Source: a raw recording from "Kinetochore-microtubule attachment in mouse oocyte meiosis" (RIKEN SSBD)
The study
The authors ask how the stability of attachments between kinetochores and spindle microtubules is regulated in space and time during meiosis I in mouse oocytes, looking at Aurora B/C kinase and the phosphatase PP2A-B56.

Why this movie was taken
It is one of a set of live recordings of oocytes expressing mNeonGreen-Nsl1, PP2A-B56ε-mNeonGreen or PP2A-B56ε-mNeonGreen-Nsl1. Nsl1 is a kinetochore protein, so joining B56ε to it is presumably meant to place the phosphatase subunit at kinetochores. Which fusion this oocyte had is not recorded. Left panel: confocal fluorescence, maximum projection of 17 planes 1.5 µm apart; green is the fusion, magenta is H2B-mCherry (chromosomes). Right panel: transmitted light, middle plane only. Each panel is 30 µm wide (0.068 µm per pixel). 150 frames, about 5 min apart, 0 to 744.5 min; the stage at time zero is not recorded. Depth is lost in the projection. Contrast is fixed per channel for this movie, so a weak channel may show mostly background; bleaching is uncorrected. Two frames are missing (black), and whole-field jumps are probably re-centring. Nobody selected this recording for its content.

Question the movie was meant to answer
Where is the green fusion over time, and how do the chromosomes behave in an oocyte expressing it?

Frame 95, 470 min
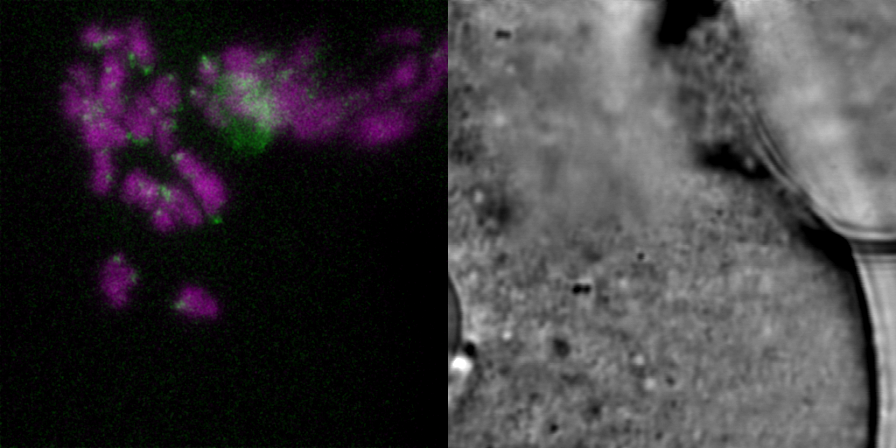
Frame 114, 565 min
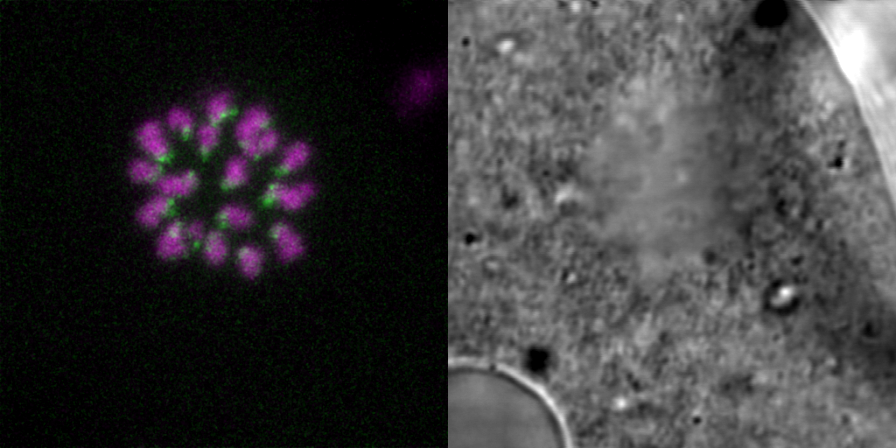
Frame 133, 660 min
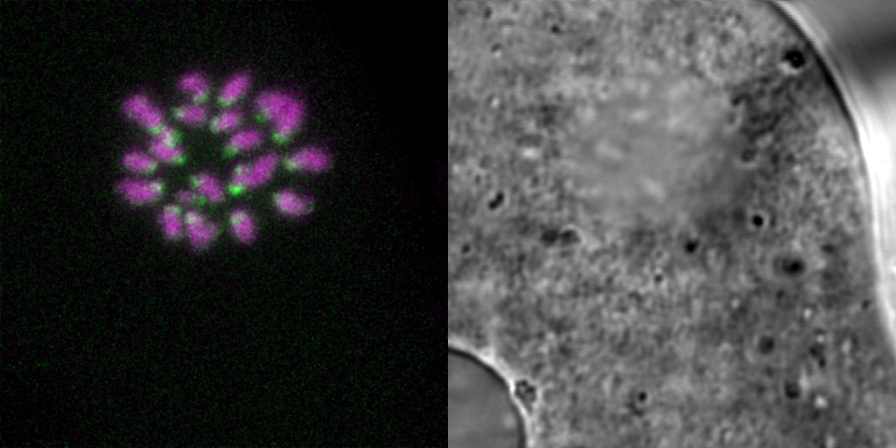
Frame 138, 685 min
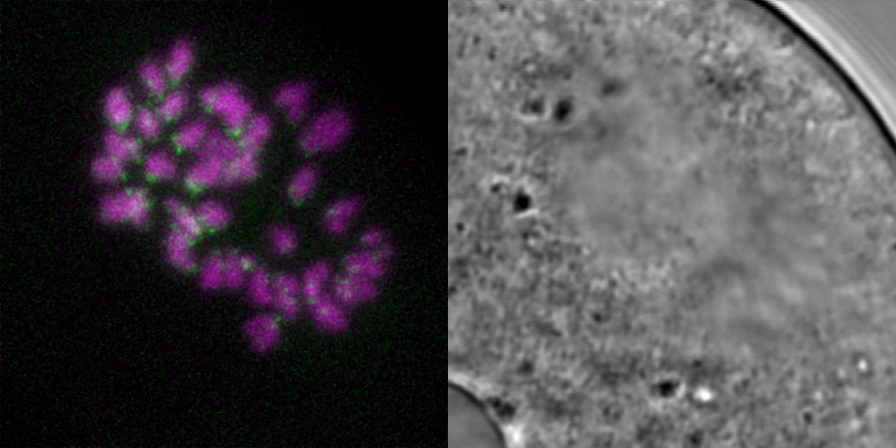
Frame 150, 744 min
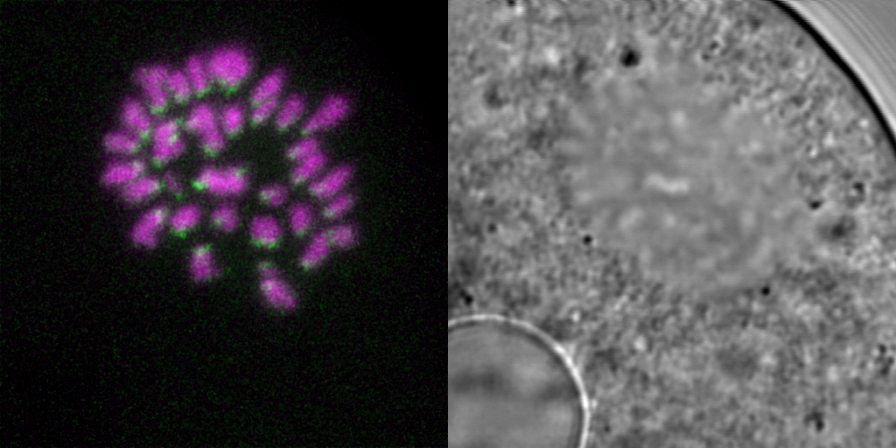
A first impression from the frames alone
The two homologue sets reunite in one spindle zone about five hours after furrowing. Seen: chromosome sets lie on opposite sides of a furrow at 385 min. The border beside the rosette is lost from the imaged plane at about 605-620 min. A second set enters at 670-680 min, the two organelle-poor zones become one by about 695 min, and 32-36 bodies form a single array by 744 min. Known: failed polar body extrusion normally regresses early, so a compartment that persists for hours and then refuses is less usual. Inference: abscission never sealed the bridge, and the border opened only after the midbody signal had decayed (dim by 485-500 min, last glimpsed near 545 min). Loss of midbody material may have removed what held the bridge closed. Tethered or overexpressed phosphatase, an intrinsically large polar body, or light damage could each be the cause.

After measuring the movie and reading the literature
Egg reabsorbs polar body chromosomes five hours later
In one mouse egg, a second chromosome set, almost certainly the one pushed into a large polar body, came back about five hours after the division furrow formed and joined the egg's own chromosomes in a single array.

First, what is missing. No membrane or tubulin marker, no z-resolved stack and no continuous view of the outer chromosomes exist, so fusion of the two compartments is inferred. This is one oocyte, 1 of 3 that divided among four movies.

A mouse oocyte normally discards half its chromosomes in a first polar body. This oocyte appears to have taken them back. Anaphase began at about 365-375 min; by 385 min a furrow with a bright green disc separated two sets. The egg's set gathered into a rosette of about 20-22 bodies and stayed so until 665 min.

From 670 min a second set entered from the polar-body side. Within 5-10 min the count rose to 36-41 and the chromosome area from 91 to about 170 µm². H2B rose about 1.7-fold, less than doubling, and it had drifted upward beforehand, so I treat it only as support.

Could the projection have produced this? It could superpose a polar body on the egg, and the incoming set is dimmer, as a deeper set would be. Three signs argue otherwise. In the unprojected transmitted-light plane, two organelle-poor zones (61 and 120 µm²) at 680 min became one of 187 µm² at 685 min. The notched outline became one smooth curve. Kinetochore sides, first poorly oriented to the joint centre (cosine 0.22), turned inward to 0.44 at 685 min and 0.51-0.66 later, as in a lone rosette. The two halves never came as close as in a lone rosette. I put true reunion at about 85%.

From furrow at about 380 min to reunion at 675-695 min is about five hours, as claimed; the border already fades at about 620 min.

The first reader's mechanism is untested. Its premise that the midbody was last seen near 545 min is wrong: chromosome-free green recurs at the field edge at 615-625 min, at about 18 units above background against about 40 at 485-505 min. Calling it the midbody remnant is inference. It is dimmer and unseen afterwards, so weakening remains possible. Chromatin near the disc, polar-body size, the fusion and light are equally untested.

The two other dividing oocytes did not repeat it: one kept a large polar body for about 8.5 h, one kept a lone egg set. A fourth never divided. The construct is unrecorded, so nothing follows about the phosphatase.

The source paper was not found. Furrow regression in mouse meiosis I is known, including 7.5% of controls (PMC3256179). What I did not find in print is the late timing and the mixing with an established egg set. It is a single case of a known kind of failure.

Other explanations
1. Intact polar body rolled over or under the egg and superposed by the projection (about 12%). For: maximum projection, moving oocyte, dimmer incoming set, H2B only 1.7x. Against: the zones merge in one unprojected optical plane at 680-685 min, the outline becomes one curve, and kinetochores turn inward and stay so for 60 min. In L18, where compartments overlap, the membrane stays visible.
2. Second set from another cell (about 2%). Against: it enters on the polar-body side with the same markers and a similar number of bodies.
3. Premature sister separation (about 1%). Against: the extra bodies enter from outside the rosette.
Causes if reunion is real, all untested: chance failure, known in untreated oocytes (favoured); chromatin near the cleavage disc, visible at 385-425 and next to it at 445-485 min; large polar body with a wide bridge; the expressed fusion; light damage (this movie was sampled most often, 5 min against 10 and 15).

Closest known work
Nearest: PMC3256179 (opened). Live mouse oocytes; meiosis-I cleavage furrows regress in 7.5% of controls and in 22% and 17.3% after dbcAMP and IBMX, giving 'one-cell' oocytes; movie legends describe furrows that regress 'eventually'. Same: the furrow forms then regresses, also in controls. Left as new: the roughly five-hour interval, an established egg rosette before return, and the mixing of the two sets; the passages read give none of these, but its figures and movies were not seen and may contain such a case.
PMC10654508 (opened) and preprint PMC10602078 (opened): mouse meiotic midbody; MKLP1 remnant persists between egg and polar body at MII. Differs: no chromosome return in the passages read.
PMC3878103 (opened): MKlp2 inhibition blocks extrusion. Differs: polar body never formed.
PMC10979585 (opened; no passage matched): KIFC3 and defective extrusion, abstract only.

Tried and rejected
Midbody gone by 545 min: rejected, since green patches recur at 615-625 min. Midbody decay as trigger: left open, since the remnant is dimmer and unseen after 625 min.
Border lost sharply at 605-620 min: softened, since a shadow and a notch linger to 670 min.
Projection overlap: made unlikely, not excluded.
H2B sum as proof of doubling: dropped to supporting evidence because of drift.
Dim green on the incoming set: not read as biology, because H2B is dim too.
First midbody detector picked up kinetochores; replaced by a chromosome-excluded mask, which still misses faint patches and picks up some small ones beside chromosomes.
Literature searches found no report of late first-polar-body chromosome return; only open papers are indexed.

